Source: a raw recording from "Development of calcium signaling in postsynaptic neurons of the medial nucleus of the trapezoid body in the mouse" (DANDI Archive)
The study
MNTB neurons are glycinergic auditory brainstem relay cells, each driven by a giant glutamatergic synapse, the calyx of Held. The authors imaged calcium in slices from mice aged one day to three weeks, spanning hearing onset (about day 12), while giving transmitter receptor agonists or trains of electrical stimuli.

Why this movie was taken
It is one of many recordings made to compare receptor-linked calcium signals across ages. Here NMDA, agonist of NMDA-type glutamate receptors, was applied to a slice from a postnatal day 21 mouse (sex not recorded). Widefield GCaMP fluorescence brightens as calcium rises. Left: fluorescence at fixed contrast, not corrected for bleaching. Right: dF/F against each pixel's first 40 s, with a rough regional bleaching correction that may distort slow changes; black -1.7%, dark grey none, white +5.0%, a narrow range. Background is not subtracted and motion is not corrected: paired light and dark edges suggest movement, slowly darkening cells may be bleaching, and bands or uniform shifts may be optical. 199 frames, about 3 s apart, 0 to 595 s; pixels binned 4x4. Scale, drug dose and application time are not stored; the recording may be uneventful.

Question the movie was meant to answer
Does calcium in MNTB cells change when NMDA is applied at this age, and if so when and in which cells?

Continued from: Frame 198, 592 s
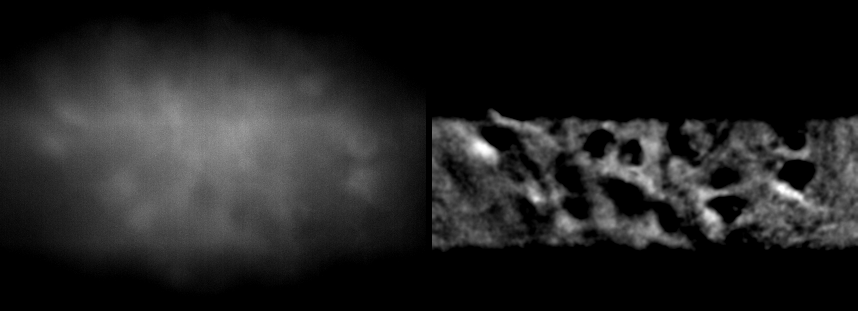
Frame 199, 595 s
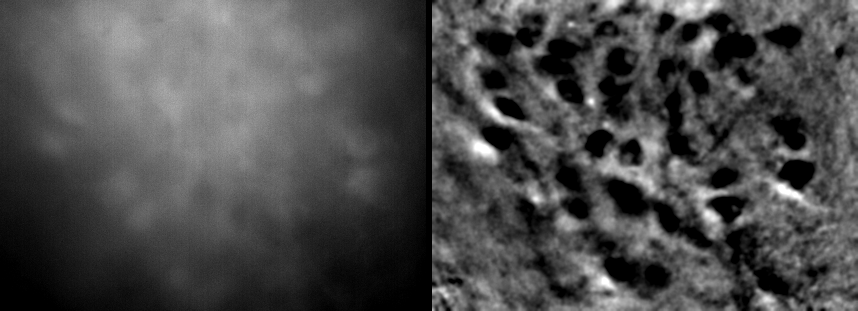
The MNTB neurons end the recording with no calcium rise that could be assigned to NMDA. As excitation light returns to the upper and lower nucleus, their somata reappear as dark discs in the same places, while raw fluorescence recovers in cells and surrounding tissue together. This is restored light, and no large, lasting response developed during the 3 s of shading.

The soma with the paler centre and the paired cells across the nucleus are unchanged in this step. Over the whole recording, however, the tissue has moved steadily and unevenly, the crescent has blurred away, and the soma beside the large bright cell has sharpened into a rim around a dark, probably nuclear, centre. The slice therefore shifted through focus as well as sideways.

Over the whole movie, then, no responding cell or onset time can be identified. Bleached somatic GCaMP and the moving focus, over near-resting calcium, remain the simplest reading, with lower resting calcium as the alternative. Small NMDA receptor currents could explain the silence, but so could magnesium block or poor drug delivery. Responses that were small, or brief and fell within the dark intervals, could have been missed.

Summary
MNTB principal neurons are glycinergic relay cells, each driven by a calyx of Held. Bath NMDA acts without glutamate release from the calyx, and calcium could enter through NMDA receptors, once depolarization relieves their magnesium block, and through voltage-gated channels. Reports differ on whether the NMDA receptor current declines after hearing onset or persists with faster kinetics (PMC5541344, PMC4929335).

Several dozen GCaMP-bearing somata begin near rest with almost flat dF/F (0 to 9 s). From about 33 s many dim, and by 195 s most lie below baseline. The slice drifts unevenly throughout, ending roughly a fifth to two-fifths of a soma's width away, and its focus changes: a crescent-shaped cell blurs away while the soma beside the large bright cell resolves into a rim around a dark centre. Dark intervals and field-wide dips affect cells and background together, and the dips recover only partly, so unstable light adds to the fading. Raw fluorescence falls about 12% in the lit band. The tissue between somata lightens late (391 to 595 s) only in the bleaching-corrected view. No soma brightens as a whole in response. Bleaching and focus drift probably dominate, although a fall in resting calcium would look similar.

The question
The movie answers only partly. I saw no calcium rise attributable to NMDA, so I can name neither an onset nor a responding cell. Followed as they drift, 14 somata show no rise above trend between 165 and 270 s, where an added rise of 0.6% of total light would have stood out. In other NMDA recordings of this study, a day 7, a day 14 and one of two other day 21 slices brighten from about 150 to 170 s. If the drug arrived on the same schedule, this slice failed to respond comparably. The other day 21 slice also gave no clear rise.

Early brightening at two places, strongest at 1.4% in the soma beside the large bright cell, rose smoothly from about 30 s and had gone by 195 s. It is better explained by movement through focus. A large, sustained nucleus-wide response is unlikely. Weak responses, or brief ones during dark intervals, could be missed. Because dose and application time are unknown, the movie cannot show that NMDA receptors are absent or ineffective at day 21.

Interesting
1. Somata lose fluorescence more than the surrounding tissue, by about 3% of total light, far more than the lamp steps predict. The same dark discs form in another slice recording from this animal given DHPG, so they are not specific to NMDA. Bleaching and defocus are likely, but recovery from raised resting calcium after slicing is possible. Moderately sure. Test: drug-free recordings at different light doses, a calcium-insensitive co-label with refocusing, and a final ionophore calibration.

2. A soma just below the large bright cell shows a dim round nucleus inside brighter cytoplasm from the start, and the soma beside the large bright cell reveals a similar one as focus shifts. Nuclear exclusion of GCaMP suggests healthy cells, since nuclear filling accompanies injury and calcium overload in slices (PMC11232372). Moderate confidence. The paler centre of the crescent cell's round neighbour is less certain, because that soma showed no distinct dim nucleus at the start. Test: confocal imaging with a nuclear dye.

3. Day 21 slices differ: one other slice brightens under NMDA and this one does not. The difference could lie in receptor expression, magnesium block, drug access at depth or cell health. Low confidence, because delivery is not recorded. Test: magnesium-free NMDA with glycine, followed by high potassium in the same slice, to separate absent receptors from unresponsive cells.

